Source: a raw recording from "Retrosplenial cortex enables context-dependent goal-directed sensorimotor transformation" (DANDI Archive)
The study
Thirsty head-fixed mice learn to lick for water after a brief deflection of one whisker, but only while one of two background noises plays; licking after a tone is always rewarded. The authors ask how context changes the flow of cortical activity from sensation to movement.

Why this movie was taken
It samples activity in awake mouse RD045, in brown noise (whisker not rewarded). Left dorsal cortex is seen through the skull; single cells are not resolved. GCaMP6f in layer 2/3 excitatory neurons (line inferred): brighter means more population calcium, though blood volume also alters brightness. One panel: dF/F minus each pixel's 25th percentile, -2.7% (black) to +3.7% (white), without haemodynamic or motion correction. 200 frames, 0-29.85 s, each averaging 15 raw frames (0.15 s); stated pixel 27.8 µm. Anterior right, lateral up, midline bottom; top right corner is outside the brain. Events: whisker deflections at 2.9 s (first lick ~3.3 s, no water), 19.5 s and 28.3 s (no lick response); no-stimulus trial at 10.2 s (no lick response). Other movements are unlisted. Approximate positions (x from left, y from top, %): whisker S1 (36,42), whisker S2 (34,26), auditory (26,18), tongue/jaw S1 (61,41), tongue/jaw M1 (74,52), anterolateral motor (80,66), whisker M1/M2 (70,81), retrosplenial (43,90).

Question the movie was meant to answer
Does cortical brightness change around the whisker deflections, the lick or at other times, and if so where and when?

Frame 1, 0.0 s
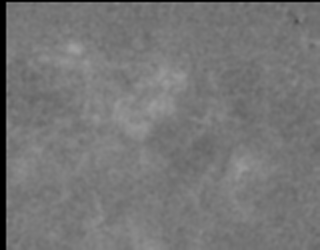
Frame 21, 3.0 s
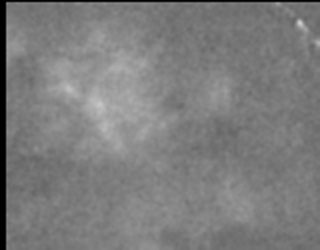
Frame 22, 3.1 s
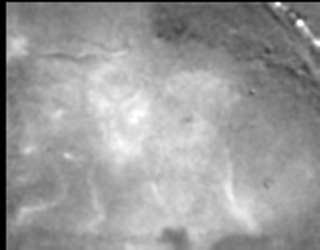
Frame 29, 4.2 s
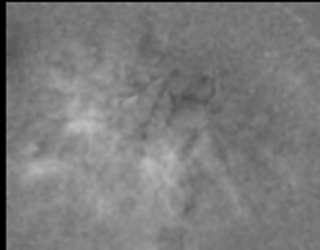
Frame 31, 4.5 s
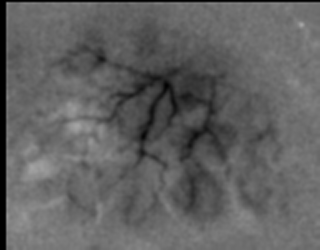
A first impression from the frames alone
Auditory cortex and a compact whisker S1 focus repeatedly brighten together without a listed sound. Frames show a spot at the auditory position together with an elevation in or beside whisker S1 at 0.0, 8.6, 22.1, 24.6 and 28.2 s. At 22.1, 24.6 and 28.2 s the S1 element is a small focus in nearly the same place. The notes treat these as separate events. Inference: a recurring cross-modal motif, either sound made by the mouse's own whisking or contact, or spontaneous co-activation of linked auditory and barrel networks. Steady noise alone should not produce transients. The examples come from sampled frames and at 21.3 s the auditory focus pairs with orofacial areas instead, so chance overlap is possible.

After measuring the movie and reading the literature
Auditory and whisker touch cortex sometimes brighten together
In one 30-second recording, 7 of 8 bright spells in the mouse's hearing cortex overlapped bright spells in its whisker touch cortex, but the touch patch was bright alone in 14 of 21 spells, the cause is unknown, and none of four other recordings clearly repeated the link.

Limits first: the deciding tests of cause (whole-session, blood-corrected seed correlation; whisker video; microphone) could not be run, and repetition came out against the claim: 0 of 4 other GCaMP movies clearly show it.

Seen in this one movie: 7 of 8 auditory bouts overlap high S1, against 2.9 expected from time shifts. The local traces correlate at 0.34 (p=0.006). Regressing global brightness and a corner motion proxy leaves this unchanged, and an atlas-placed S1 box gives the same. The overlap thus exceeds shifted-time chance here, although times and box were first picked from the same clip.

The narrower claim, a compact S1 spot in one place that accompanies auditory cortex, is not supported. 14 of 21 S1 bouts occur without raised auditory activity. The S1 maximum moves up to 21 px among the three events said to share a place. The largest auditory event (1.19% at 24.6 s) has a weak S1 partner. Isolated auditory peaks coincide in 3 of 4 cases, p=0.26. The first 11.5 s alone are not significant, and at the finest filter scale nothing remains without the named events. A medial patch correlates equally. Of five named events, one precedes a movement burst, one contains a whisker deflection and one is at the clip edge.

The missing repeats are weak evidence: injected coupling as weak as the main slope (0.25) was mostly missed, while 0.5 was found in all four.

Data handling matters. Averaging 15 raw frames into 0.15 s can turn successive events into simultaneous ones and mixes pre- and post-stimulus time at 28.3 s. The excerpt is 3,000 of 453,837 raw frames, so selection and chance remain possible. Widefield summing and scatter blur depth and neighbours, but the two areas are over 60 px apart, too far for one blurred spot. Subtracting a percentile cannot create the timing; uncorrected blood could add shared changes.

My inference is shared state or small movements (about 55%); a specific auditory-barrel link is about 20%. Neither cause was tested. Auditory identity rests mainly on the atlas, since only 1 of 3 tones in other mice gave a clean local rise.

The nearest paper opened is the source itself, whose spontaneous seed maps list no auditory seed. Auditory-somatosensory axons, whisking effects in auditory cortex and cortex-wide movement-linked ensembles are known. What is left is a weak, single-clip example of a known kind.

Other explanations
Specific auditory-barrel co-activation, about 20%. For: 7 of 8 bouts; r=0.34 (0.34 atlas box); 2 of 294 boxes exceed S1 at named times. Against: 14 of 21 S1 bouts alone; 0 of 4 repeats; medial patch equal.
Mouse-made sound, whisking or twitch drives both, about 10%. For: spontaneous whisking modulates some auditory neurons (PMC13326863). Against: at 24.6 s corner change is low (15th percentile), a crude proxy. Whisker video and microphone tests cannot be run here.
Chance or selection in one short clip, about 10%. For: times and S1 box were chosen from this clip; 8 of 294 overlapping boxes have p<=0.01; early half not significant. Against: 0 of 180 shifts match 7 of 8.
Blood or motion artefact, about 5%. For: no haemodynamic correction; vessels dominate after the lick. Against: regression leaves r=0.34; the main foci are compact and brighten.

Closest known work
Nearest: PMC13313688 (opened, passages): same dataset, spontaneous pre-stimulus seed correlations among whisker, orofacial, motor and retrosplenial areas; averaged, no listed auditory seed. Left as new: only this clip's auditory-S1 overlap, not clearly repeated.
PMC4174042 (opened, passages): direct mutual axons between rat primary auditory, somatosensory and visual cortex; anatomy.
PMC13326863 (opened, passages): 6.3% of auditory cortex neurons modulated by spontaneous whisking; no barrel imaging in the passages read.
PMC11136495 (opened, passages): spontaneous ensembles across cortex aligned with movement and arousal; no two-focus auditory-S1 motif in the passages read.
PMC5883328, PMC7012892 (abstracts only): arousal effects vary by sensory area; sound modulates whisker S1/S2.

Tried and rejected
Raw area traces (0.85) are uninformative because all areas correlate. The untrimmed lag peaks at 0 to 0.15 s with auditory slightly first (0.34, 0.35); my earlier trimmed lag run dropped 20 frames at each end. At 24.6 s an S1 spot is instead visible at 24.15 s, about two frames before the auditory rise, though the S1 box mean there is only 0.01, so no order is claimed.
Tone check of the auditory position: 1 of 3 tones clean (RD052, 9.9 s: local contrast 0.07 to 0.47 by 10.05 s); RD052 17.2 s no prompt rise; RD057 9.8 s ambiguous, local rise from the 9.75 s bin but broad brightening already at 9.6 s. I withdraw my earlier statement that RD057 was the clear case. Auditory identity therefore rests mainly on the atlas position.
No near-duplicate frames. Not runnable: whole session, haemodynamic correction, whisker video, microphone.

